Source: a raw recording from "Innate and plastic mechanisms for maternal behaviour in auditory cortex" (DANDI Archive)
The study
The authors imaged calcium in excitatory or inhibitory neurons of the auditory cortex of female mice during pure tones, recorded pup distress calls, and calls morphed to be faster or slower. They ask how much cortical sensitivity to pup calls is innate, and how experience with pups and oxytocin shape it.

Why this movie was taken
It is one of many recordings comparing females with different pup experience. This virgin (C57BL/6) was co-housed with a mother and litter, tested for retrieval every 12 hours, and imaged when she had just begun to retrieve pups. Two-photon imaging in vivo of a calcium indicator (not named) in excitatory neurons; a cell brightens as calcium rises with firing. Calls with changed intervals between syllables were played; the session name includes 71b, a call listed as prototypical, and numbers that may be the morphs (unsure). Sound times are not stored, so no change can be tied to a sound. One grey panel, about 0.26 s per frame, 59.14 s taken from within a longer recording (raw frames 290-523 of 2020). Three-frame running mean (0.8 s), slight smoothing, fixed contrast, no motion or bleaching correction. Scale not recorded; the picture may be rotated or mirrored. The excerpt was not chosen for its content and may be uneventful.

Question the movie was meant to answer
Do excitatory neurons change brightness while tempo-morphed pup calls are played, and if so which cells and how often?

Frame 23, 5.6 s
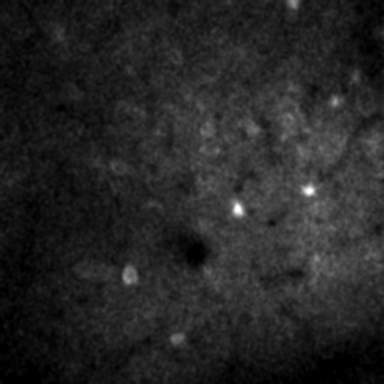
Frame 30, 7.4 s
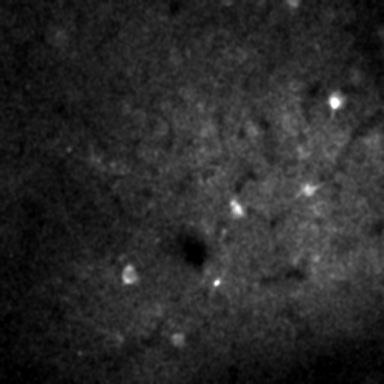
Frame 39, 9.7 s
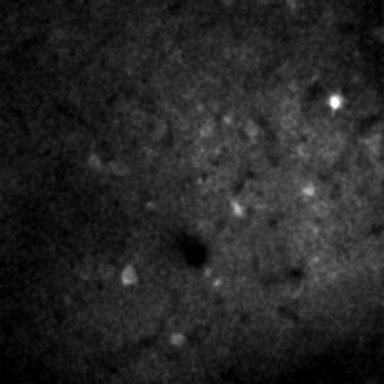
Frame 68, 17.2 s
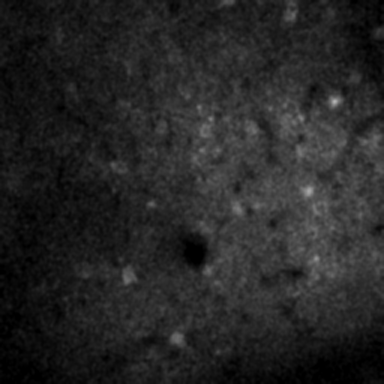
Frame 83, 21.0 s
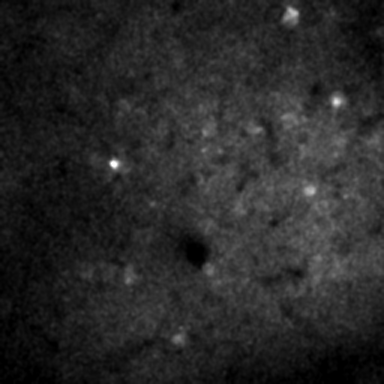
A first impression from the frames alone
Side processes of the compact soma light in modest events but are not visible in its largest one. Seen: the soma is bright near 4.9 s without clear side processes. At 7.4-8.4 s both processes show although the soma is only moderately bright. At 23.6 s and 35.3 s soma and processes rise together. At 55.6-57.3 s the soma saturates more strongly than ever, yet the opposed processes are not evident and a different, straight lower process appears. Established: back-propagating spikes would normally be expected to load proximal dendrites more during a stronger burst. Inference: dendrites may be recruited by local input separately from somatic firing, the side processes may belong to another neuron crossing this soma, or the plane shifts near 5.5 s and 50-55 s moved the processes out of focus. This separation goes beyond the notes' statement that dendrites fade faster.

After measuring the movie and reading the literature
Another cell's dendrite may cross this neuron
In one minute of one recording, two thin arms beside a bright nerve cell do not brighten in step with it, most likely because they are one branch of another cell passing over it, but a change of imaging depth is not ruled out for two of its brightest moments.

The test that would settle this, a structural stack, is not available, and the depth-matched comparison is incomplete. Texture at 4.9 s and 55-57 s falls outside the range found while the field was stable (0.74-0.75 against 0.77-0.84); only 57.6-58.4 s of the large burst is inside it. Depth change is therefore not ruled out for those moments.

What is seen, in one cell and one minute: in 2 of 2 strong soma bursts the lower-left process stays within noise (-1 to 360, limit 393), whereas at 23.6 s and 35.3 s it rises by 1502 and 1164 with a much weaker soma. The 7.4-8.4 s event named by the first reader is visible but just misses the null limit. Frames 86-88 are a soma burst with some process signal, so the processes are not always dark when the soma fires. The best within-plane evidence is that pair of events: soma peaks at frames 86-88 and 93-96 are equal, the processes differ 2.4- to 3-fold. Across 7 events the two processes follow each other (0.96) and no relation to the soma is detected.

In both clear process events, the two processes form a continuous arc above the soma centre. Moving a static soma does not create it. In two further recordings of the same soma, 3 of 3 strong bursts light a different, reproducible set of arms (r 0.79-0.85), with the lower-left position within noise. The start of main's largest event loads on those arms (0.31, limit 0.15) and not on the arc (0.07), so the straight lower process is probably the cell's own. The arms score weakens later in that event (0.12). No clear arc event occurs in the other two recordings, so I cannot say that the arc was in focus there.

The best reading, an inference at about 65%, is a neighbour's dendrite crossing the soma, which the first reader listed as a rival. Loss of the cell's own processes through depth change is about 20%, dendritic activity of the same cell about 12%, artefact about 3%. The cause is untested.

Overlap of this kind is known: PMC8815790 illustrates a false transient in a soma trace that comes from a dendrite. Nothing in kind is left as new. The record does not mention it and the source paper could not be opened. Averaging over 0.8 s cannot make events 5-7 frames apart, but a single optical plane merges overlapping objects, and the excerpt is a small part of the recording. If the reading holds, a soma region here would partly count the 23.6 and 35.3 s events as the cell's own.

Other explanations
(A) Depth change moved the cell's own side processes out of focus, about 20%.
For: 4.9 s and 55-57 s are outside the stable texture range; small field jumps near 5.5 s and 50-55 s; the cell's arms look different in 961/964.
Against: frames 86-88 and 93-96, within one plane, differ 2.4- to 3-fold in process signal at equal soma peak; 57.6-58.4 s is in range with no clear arc (score 0.10) although the soma is still clipped; a nearby dendrite at (331,228) is in focus at both 23.8 and 58.4 s.

(B) Local dendritic activity in the same neuron, or supralinear dendritic loading in the second of two bursts, about 12%.
For: processes abut the soma; frames 86-88 show a soma burst with both processes; 91-97 follows it within 1.5 s.
Against: continuous arc over the rim; UR and LL co-vary.

(C) Motion, saturation or display artefact, about 3%.
For: clipping and halo at 55-59 s; motion makes rim crescents.
Against: 0.5-1.5 px shifts of a static soma give at most 22 at UR and negative LL.

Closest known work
Nearest: PMC8815790 (opened, passages). Its Fig. 1 text describes false transients in a neuron's two-photon trace whose spatial profile does not match the cell, one of them from a dendrite. Same: a process contaminating a soma region, recognised by shape. Differs: a method paper; no pup calls. Left as new: nothing in kind, only this example.
PMC6974354 (opened, passages): V1 layer 5, high soma-tuft coupling, branch-specific activity rare; other area and dendrite type.
PMC9233502 (opened, passages): auditory cortex L2/3 dendrites, traced to the soma with z-stacks, the control missing here.
PMC6664352 (opened, passages): review, notes neuropil contamination.
PMC13475495 (abstract only): CA3 dendrites generally synchronous with soma.

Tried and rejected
- The short arc in rec_15980964 (frames 152-154), counted as support in my first draft, is dropped: its arc score equals the null limit (0.19) and the lower soma falls by 570, as a small motion would give.
- A nine-offset search for LL gave 891-1015 at 55-59 s and 630-721 in 961/964, above its limit of 454. Some offsets fall towards the soma, so halo and own arms probably explain this, but it means LL silence holds only at the fixed position.
- Gain-plus-shift fits of the soma disc were confounded by saturation and are not used.
- A shared parent for the arc and the dendrite at (331,228) was dropped: they do not co-occur at 1.5, 35 or 58 s.
- Moderate soma rises in 961 (frames 87-104) show no arc (scores 0.05 and 0.01).
- Averaging: the clip is a 3-frame (0.8 s) mean with 0.9 px smoothing. It could blur order within 0.8 s but cannot produce separate events 5-7 frames apart. Single-plane imaging projects objects within the focal depth onto each other, which is the proposed cause. The excerpt holds 234 of 2020 raw frames, so the event counts may not represent the whole recording.

